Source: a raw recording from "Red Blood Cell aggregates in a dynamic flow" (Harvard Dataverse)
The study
The authors developed an automatic method to detect red blood cell aggregates in microchannel flow. Human red cells in their own plasma are sheared by a co-flowing second stream. The collection has one recording per condition: two samples (#6 at 23 °C, #11 at 37 °C, so sample and temperature are confounded), three hematocrits and five flow rates.

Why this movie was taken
It is the 5% hematocrit, 7.5 µL/hr condition of sample #6 at 23 °C (listed shear rate 5.3/s). Transmitted light, 20X, one panel cropped to the blood layer (entraining fluid above, wall below; inferred). Only the processed video exists: colour is no stain or identity but detected object size in each frame, blue small, green medium, red large (order inferred, limits unknown). Small black circles appear to mark centroids. Touching or overlapping cells can be tinted as one object, so a colour change need not mean binding or break-up. Motionless specks are probably dirt. About 0.54 µm/pixel (inferred). 60 frames, 0.125 s apart as listed, subsampled from 160 frames/s. Time since flow onset is unknown; no stimulus is recorded.

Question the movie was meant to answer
What sizes of cell groups are detected under this flow condition, and how do they move and change, if at all?

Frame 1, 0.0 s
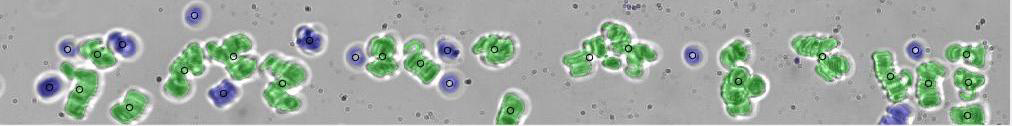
Human red cells suspended in their own plasma are being carried along a microchannel, with a co-flowing stream shearing the blood layer from one side. In other work, fibrinogen and other large plasma proteins draw the flexible biconcave discs face to face into rouleaux, either by bridging membranes or by depletion from the gap between them. This weak attraction is reversible: slow shear can bring cells into contact, while stronger shear pulls stacks apart. At a listed 5.3/s and 5% hematocrit, the recording asks which group sizes persist and whether they change as they travel.

The cells are already substantially aggregated. Many groups show the parallel ridges expected of discs stacked edge-on, and several stacks join at angles into short, branched clusters, as in the close-up. Most groups fall in the medium detected-size class; a minority are small, and none is tagged large. Some small objects are round single cells, but others look like short stacks or overlapping cells, so this class does not equal singles. Clear plasma separates the groups, as expected for dilute blood, probably limiting encounters. One frame cannot separate adhesion from overlap in projection, nor show motion.

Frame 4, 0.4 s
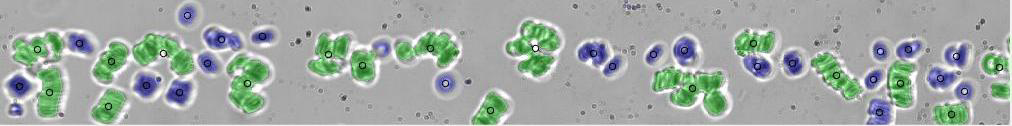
Shear is dismantling the branched groups faster than it is rebuilding them. All the cells drift the same way, but groups beside the wall travel at roughly 30 µm/s while those in the upper layer reach about 100 µm/s, so any cluster spanning the layer is pulled and turned. Several shed pieces: a trailing limb leaves the central branched cluster and then loosens further, a cell drops off the arched cluster, and an upper pair draws apart with widening clear plasma between them. One cluster swings from upright to lying along the flow.

In the close-up, the end cell of a stack bends into a hook beside a faster passing group, then the stack is left without it; it was probably peeled off. Straight, face-to-face stacks largely persist, suggesting that angled, small-area contacts are the weaker joints. Some splits could still be overlapping cells sliding apart. Two round single cells barely move among fast neighbours, so they probably lie at a slower depth, near the channel floor or roof.

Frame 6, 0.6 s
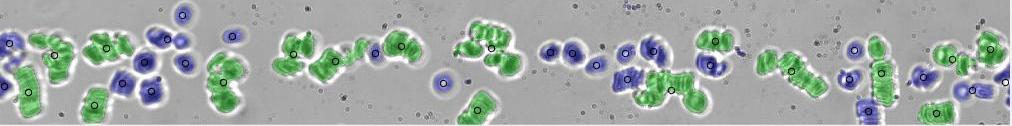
Shear is now both breaking and making contacts in rough balance, with about 40 separate groups in view throughout rather than a rising number. The arched cluster sheds its trailing, wall-side piece, seen rounded up in the close-up and falling steadily behind the faster arch. In the large branched cluster, the leading stack advances about 20 µm while the round cell at its rear covers only about 11 µm, so the cluster lengthens and the stack becomes a separate object. Its single-frame "large" label just before this was not growth, since the same cells were already present.

The same speed differences also drive collisions. A fast single cell catches the top of the slower upright stack, and an oblique stack gains on the cell ahead until they touch. Neither newcomer shows face-to-face alignment, so these may be passing contacts or overlaps rather than adhesion. Straight stacks near the wall stay intact, which supports their broad face-to-face contacts being the stronger ones.

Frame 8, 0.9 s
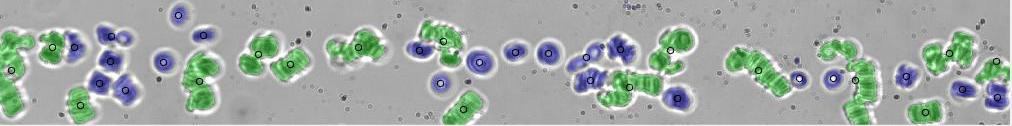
Shear keeps exchanging cells between groups rather than simply shrinking them. Trailing round cells leave two branched clusters: one falls behind the fast arch, and another nearer the wall drops behind its stack at about 37 versus 70 µm/s. Farther downstream, the oblique stack parts from a loose trailing segment, which stays with the group behind; the plasma gap widens from about 5 to 10 µm. These losses occur at angled, small-area joints, while ridged stacks stay whole.

Meanwhile, faster groups run into slower ones. In the close-up, a branched group sweeps over an upright wall-side stack until their outlines meet. At another upright stack, the lower end reaches a shorter stack lying against the wall at 0.8 s. The two, separate until then and moving at about 40 and 22 µm/s, now form one kinked chain, end to end. The cells at this stack's upper end trail forward as a hook, so that contact has lasted about 0.25 s, though adhesion remains unproven. By contrast, two single cells that apparently overlapped separate cleanly, probably passing at different depths.

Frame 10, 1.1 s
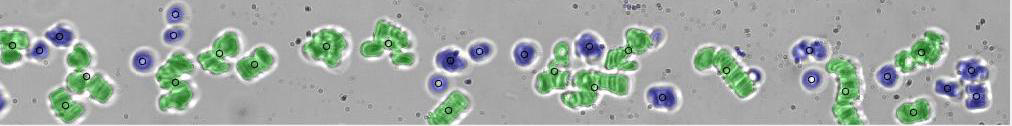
Most of the recent collision contacts are failing, so shear is bringing cells together without making lasting bonds at each touch. The hook-like upper cells pull off the upright stack, advancing at roughly 55 µm/s against about 20 µm/s for the stack and opening clear plasma between them. In the close-up, the upper branched group likewise slides past the other wall-side stack. Their contacts were probably brief or partly projected overlap, too short or poorly aligned for discs to settle face to face.

Encounters continue elsewhere. Loose cells converge near the wall and become one medium object, while the fast arch closes on the cell ahead; neither shows new stacking. Another irregular cluster folds rather than breaks: its rear outruns its front, shortening it from about 32 to 24 µm, so some groups act as flexible assemblies. Ridged stacks stay intact, again favouring broad face-to-face contacts as the durable ones.

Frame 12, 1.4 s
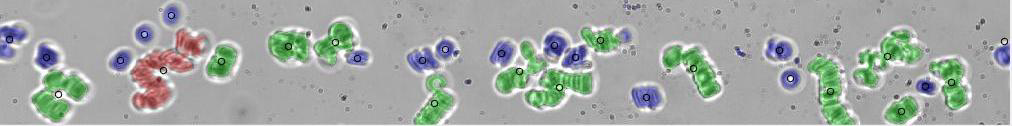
Shear is again joining and separating groups at once, and the first sizeable merger comes from a collision. A branched group in the upper layer, moving at about 80 µm/s, overtakes an upright cluster nearer the wall doing about 50 µm/s. The plasma between them closes, and together they are tagged large. Their cells meet at an angle, without new stacking, so this may be temporary contact or overlap.

Elsewhere, an upper cell leaves a wall-side cluster, pulling ahead at roughly 70 versus 40 µm/s, while the two stacks left behind remain together. A fast upper group also drops its trailing cell.

Not every join is biological: the near-stationary round cell is counted with a wall-side stack only because the stack slides under or over it, probably at another depth. In the close-up, the linking cell's label flickers, but it now looks elongated between its neighbours, perhaps stretched or turned edge-on. The longer ridged stacks stay whole, and one oblique stack turns more upright without breaking.

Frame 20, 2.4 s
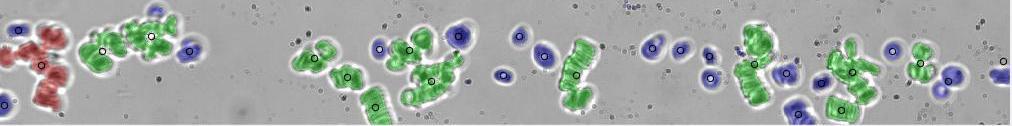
Shear now lets one joined group survive, while contacts made only by overtaking come apart. The large merger formed just before travels about 65 µm over this second without coming apart, its parts swinging about flexible joints; passing overlap is now less likely than real adhesion, though face-to-face stacking is still not visible. An upright stack overtakes a slower wall-side cell group, which lies against its lower end for about 0.5 s. The group mostly keeps near 40 µm/s while the stack runs at 60–70 and slides past, so they show little grip on each other.

The long kinked chain reaching the wall parts at its kink by 1.8 s. Its two ridged stacks met end to end about a second earlier and kept their own speeds, roughly 40 and 22 µm/s, throughout; they separate where they met, each still whole. This is a failed contact, or overlap, rather than a snapped rouleau. A faster upper group then meets the upper stack.

In the close-up, groups pass through, followed by a lone disc at about 110 µm/s, which has drawn clear of the upright stack. Upper groups merge, then regroup against a slower stack ahead. Near-stationary cells are passed over without being carried off, so some apparent joins are only overlap in depth.

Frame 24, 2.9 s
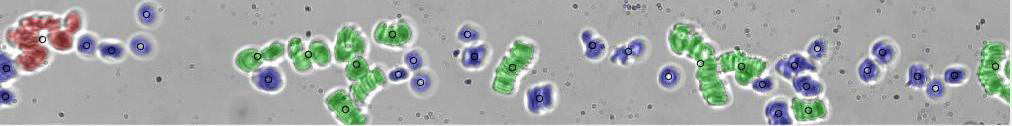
Shear is now stretching groups until their joints fail, while faster groups pile into slower ones ahead. Downstream, two upper-layer groups meet and stay together for about 0.4 s as one large object moving at roughly 100 µm/s. The only cell it clearly sheds is a trailing round one, which falls back at about 80 µm/s.

Farther upstream, a compact branched group unfolds along the flow from about 35 to 50 µm. Its wall-side arm comes off first, then the remaining chain parts, and its front closes on a tilting upright stack. That stack leans forward as its upper end outruns its lower, but it stays whole.

The cell group beside another upright stack's lower end drops clear, at about 45 versus 70 µm/s. Much the same speed difference held during their half-second contact, so the stack was passing it rather than holding it. In the close-up, the earlier merger's lower limb separates only briefly in labelling before the cluster leaves view, so its eventual fate is unknown.

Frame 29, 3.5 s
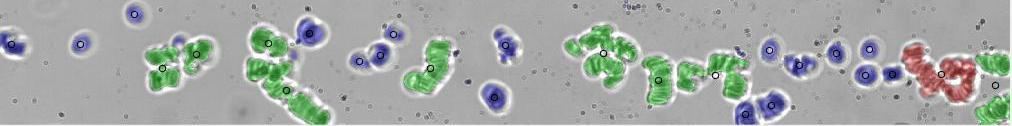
Shear is swapping partners between groups rather than steadily building or dismantling them. Downstream, a faster upper branched group runs onto a wall-side stack and stays in contact for at least half a second. The upper cells move at roughly 65–70 µm/s and the stack keeps the 30–35 it had before, so this contact transmits little pull; the assembly tilts into a leaning chain, and its top part begins to separate. In the close-up, a disc seen edge-on arrives from behind at about 110 µm/s and disappears against this group, where joining cannot be told from overlap.

Farther upstream, a trailing oblique stack sweeps over the top of a slower upright one and leaves with the upper group. The upright stack drops behind still whole, so its internal face-to-face joints probably outlast its angled contacts. Behind it, loose cells and a short stack link into a string that is closing on it.

Another stack's new hook is not bending: its lower end has reached a near-stationary round cell, probably at another depth. Near the wall, a short ridged stack becomes smooth and rounded, consistent with shear tumbling it. The newest large cluster, curled around plasma, stays together for about 0.4 s.

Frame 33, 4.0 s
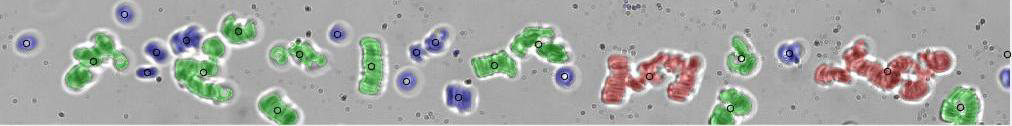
Shear is breaking up one leaning chain while collisions build a new large cluster in view. The upright stack that dropped behind is reached by the string of cells and short stack following it; by 3.9 s they travel as one two-limbed cluster, its upright limbs about 39 µm apart and bridged by angled contacts.

The wall-side ridged stack drops off the downstream chain, at roughly 30 versus 70 µm/s, and about 14 µm of plasma opens between them; the stack itself stays whole. The chain's upper ridged piece then pulls slightly ahead, leaving a round cell joined by a narrow neck. In the close-up, an edge-on disc emerges from the chain's downstream side at a steady 120 µm/s, about the pace at which one entered it, so it probably passed at another depth. Similarly, a slow round cell reappears behind an upright stack that stays intact.

Farther upstream, a stack turns from rounded to ridged as it slides past the arched group and ahead, at about 120 versus 70 µm/s, consistent with tumbling at a faster depth. The curled cluster opens along the flow, keeps its new trailing arm for about 0.4 s and reaches two cells ahead. A round cell counted with its top was near-stationary before contact, so that part is overlap.

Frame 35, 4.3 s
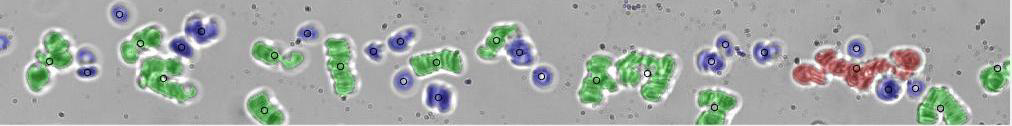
Shear is breaking narrow joints while leaving broad, face-to-face ones intact. In the close-up, a round cell tethered to the branched group by a thin membrane neck comes free and drops back slightly, at roughly 65 versus 80 µm/s. Such a neck suggests that the last patch of adhesion stretched the flexible membrane before letting go, though a thin overlap could look alike. Behind the leading cluster, a trailing cell is likewise left by a faster group, and the edge-on disc slides past it at about 125 µm/s, supporting passage at another depth.

The fast ridged stack keeps its shape and draws about 8 µm clear of the arched group, so that contact did not last. Just downstream, faster upper cells catch a slower cell ahead and touch it, without stacking.

The curled cluster, now elongated, sheds a wall-side cell and moves clear of near-stationary round cells, which it passed without carrying them off. The two-limbed cluster is split only by labelling: its halves move closer together.

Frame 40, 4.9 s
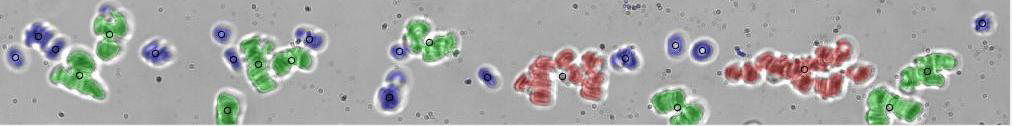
Shear is bringing groups together while large clusters bend rather than break. The fast ridged stack, at about 120 µm/s, runs up to the upright stack ahead, which is moving at 70, and a single cell reaches the upright stack's top. The fast stack loses its ridges and looks rounder as it arrives, so it has probably tumbled to show its discs face-on. No new face-to-face stacking is visible, and contact is too recent to call adhesion.

Just ahead, a curved trailing cell falls off its group, at about 50 versus 90 µm/s, another failure at an end joint. The round cell freed earlier is met by the next upper group and now hangs beneath it. In the close-up, a short wall-side stack turns rounder as it slides under a slow round cell, so their apparent doublet is only overlap.

The two-limbed cluster folds, its limbs closing from about 34 to 28 µm apart, and stays joined, about a second after it was assembled. The elongated cluster, earlier curled, lengthens, but part of its gain is overlap with a near-stationary cell.

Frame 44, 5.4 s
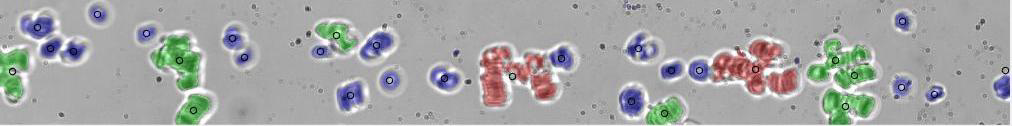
Shear is thinning clusters at their ends while one stack overtakes another. The fast stack that reached the upright one does not settle against it. It keeps at least about 100 µm/s against 70–85 for the upright stack and crosses it in 0.5 s, its ridges now showing on the leading side. The group shortens from about 40 to 27 µm only because the two overlap, probably at different depths.

The elongated cluster loses cells at both ends. Two leading cells draw off in file at roughly 65 and 57 µm/s, while a trailing cell drops back at 43 and is met by the next group. The cluster's faster upper part folds forward, so it becomes shorter without breaking up. A branched upper group does split, its ridged rear arm falling behind.

In the close-up, the round cell that hung under an upper group comes free again, and a faster follower closes on it. It keeps near 65 µm/s whether attached or free, so the joint pulled on it little. The two-limbed cluster holds; its brief split is labelling. Several near-stationary round cells are uncovered, again showing overlap rather than binding.

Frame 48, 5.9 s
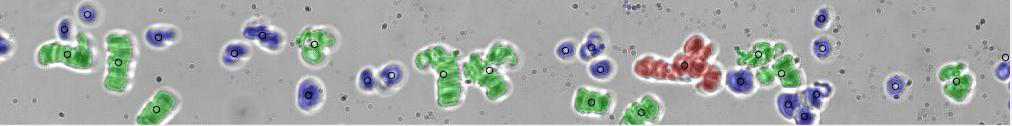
Shear is sorting cells by speed more than building lasting bonds. The fast stack emerges downstream of the upright stack and pulls clear. Its leading edge holds close to 120 µm/s, while the upright stack stays near 70, so it probably slid past at another depth. In the close-up, the upright stack also clears a slower wall-side oblique stack, at about 40 µm/s, without joining it; both remain intact.

The elongated cluster sheds its trailing block, which falls behind at about 46 versus 56 µm/s and is reached by the faster group behind. Cells at its front regain one of the leading cells and form a tapering chain, so that departure was incomplete, while its upper cells keep swinging forward.

The two-limbed cluster's split in labelling is not a break: its halves stay about 25 µm apart and travel together. Passing groups again uncover near-stationary round cells.

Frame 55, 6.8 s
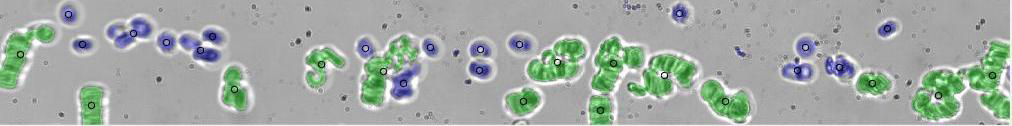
Shear is re-pairing pieces of the two big clusters. The two-limbed cluster's hooked upper arm, moving at roughly 75 µm/s against 46 for its upright stack, peels away, arches onto a slower single cell ahead and travels on with it. The cluster's two limbs meanwhile fold together, from about 25 to 16 µm apart, so it loses an end yet becomes more compact, nearly three seconds after it was assembled.

The elongated cluster's upper block swings forward over its leading limb, and this front part then parts from the rear stack. That narrow gap could still close. A fast upper group running over the trailing block reaches the same rear stack, without visible face-to-face stacking.

Small groups change too: an edge-on disc at 83 µm/s catches a slower wall-side cell group, and another cell holds an upright stack's rear top corner for about 0.25 s, moving at the stack's own pace. Wall-side stacks turn upright or tumble from ridged to smooth without breaking, again pointing to angled joints as the weak ones.

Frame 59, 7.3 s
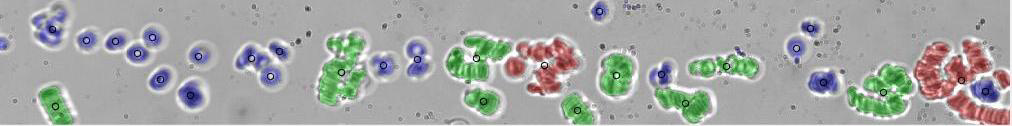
Shear is pulling clusters apart along the wall-to-centre speed gradient, and some freed cells are picked up by the next group. An upper block swings off its wall-side stack, at roughly 70 versus 25 µm/s, and plasma opens between them. Just before, an edge-on disc crosses that joint at a steady 105 µm/s; it was probably at another depth, so the brief "large" label was partly overlap. Ahead, a round cell drops off the leading branched group and meets this block, without visible stacking.

Farther downstream, a small upright group splits: its upper cell outruns the wall-side part, at about 78 versus 50 µm/s, and the latter turns smooth and round, consistent with tumbling.

The ring-like cluster upstream opens along the flow, from about 28 to 34 µm, and its thin neck to the following group gives way, though the gap is still narrow. In the close-up, the large class reflects an already branched group entering view and touching the ridged stack, not growth by new stacking.

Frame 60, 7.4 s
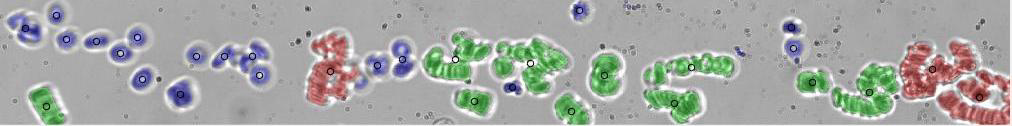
Shear is still sorting cells by speed, and one collision brings a ridged upper stack, moving at about 100 µm/s, onto a slower single cell ahead doing roughly 35. Their outlines now meet, end to end but without visible new face-to-face stacking, so adhesion is unproven. The stack itself stays whole in the close-up; the dark object above it is fixed and probably dirt.

The swinging upper block drops from the large to the medium class as a small disc clears its wall-facing side, at roughly 110–120 versus 60 µm/s. This is probably the edge-on disc that crossed its joint earlier, supporting passage at another depth rather than breakage.

Upstream, the entering branched group and its wall-side stack are now detected separately, but their gap is narrow and could close. Farther downstream, a loose file of single cells spreads out, suggesting little attraction among them. Another group's new large label adds no obvious cells.

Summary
Human red cells in plasma travel as singles, ridged stacks and branched clusters. In other work, plasma proteins hold such stacks together weakly and reversibly, with fibrinogen bridging favoured in plasma [PMC9763627]. Here the cells are already aggregated at 0.0 s. Wall-side groups move at roughly 20–50 µm/s and many upper ones at 70–120 µm/s, and this difference both breaks joints and drives collisions. Branched groups shed end cells from 0.4 s. Many contacts are only overtaking: two stacks that meet end to end at 0.8 s keep their own speeds and part at the same joint by 1.8 s, and a fast stack crosses an upright one between 4.9 and 5.9 s. Others last: a merger at 1.4 s survives until it begins to leave view, and a two-limbed cluster assembled by 3.9 s folds, loses an arm by 6.8 s and is still together at 7.4 s. Ridged stacks mostly stay whole while turning. At 7.4 s singles, stacks and large clusters still coexist. Mean group size drifts up unevenly as different groups enter, with no clear trend toward full aggregation or dispersal.

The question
The movie answers this partly. Each frame holds about 19 small, 11 medium and 1–2 large objects, carrying roughly 29, 55 and 16% of the detected area; large ones are absent at 0.0 s and in nearly every frame after 1.4 s. The class limits lie near two and seven single-disc areas, but classes do not count cells, because overlap and flickering labels make false mergers and splits. Groups all drift one way, faster away from the wall, and they tilt, tumble, fold, split and meet (0.4, 2.4, 4.0 and 6.8 s). Several large groups entered already assembled, but at least one was built in view. Adhesion is rarely proven, since partners often keep their separate speeds during contact. One recording cannot give the effect of flow, hematocrit or temperature; in a sister study, size at 5% hematocrit depended little on shear rate [PMC6053157].

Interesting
First, clusters fail mainly at angled or end joints, while face-to-face stacks usually survive, as if rigid stacks turned on flexible hinges. I am fairly confident of the pattern, less of the cause. Contact area alone may not set strength: pulled doublets in plasma can grip harder as contact shrinks [PMC9763627], so these joints may be too young to have settled, or partly overlap. Joint lifetime could be measured against contact age, area and angle, with fibrinogen varied.

Second, one round cell was freed from a narrow neck at about 4.3 s, then hung under another group until 5.4 s. A last adhesive patch may have stretched the membrane, but the cell kept near 65 µm/s attached or free, so confidence is low. Membrane dye with fast, high-magnification imaging, or optical-tweezer separation, would test this.

Third, the cells' speed falls from about 85 to 30 µm/s toward the wall, a gradient near 1/s against the listed 5.3/s. This ratio does not depend on the length scale, only on the frame interval, though groups spanning the layer smooth it. Cells at another depth than the tracer plane, perhaps settled toward the floor, could explain it, and weak shear would help clusters persist. I am moderately confident of the low gradient, not of the cause. Tracer velocimetry at the cells' own depth would settle it.

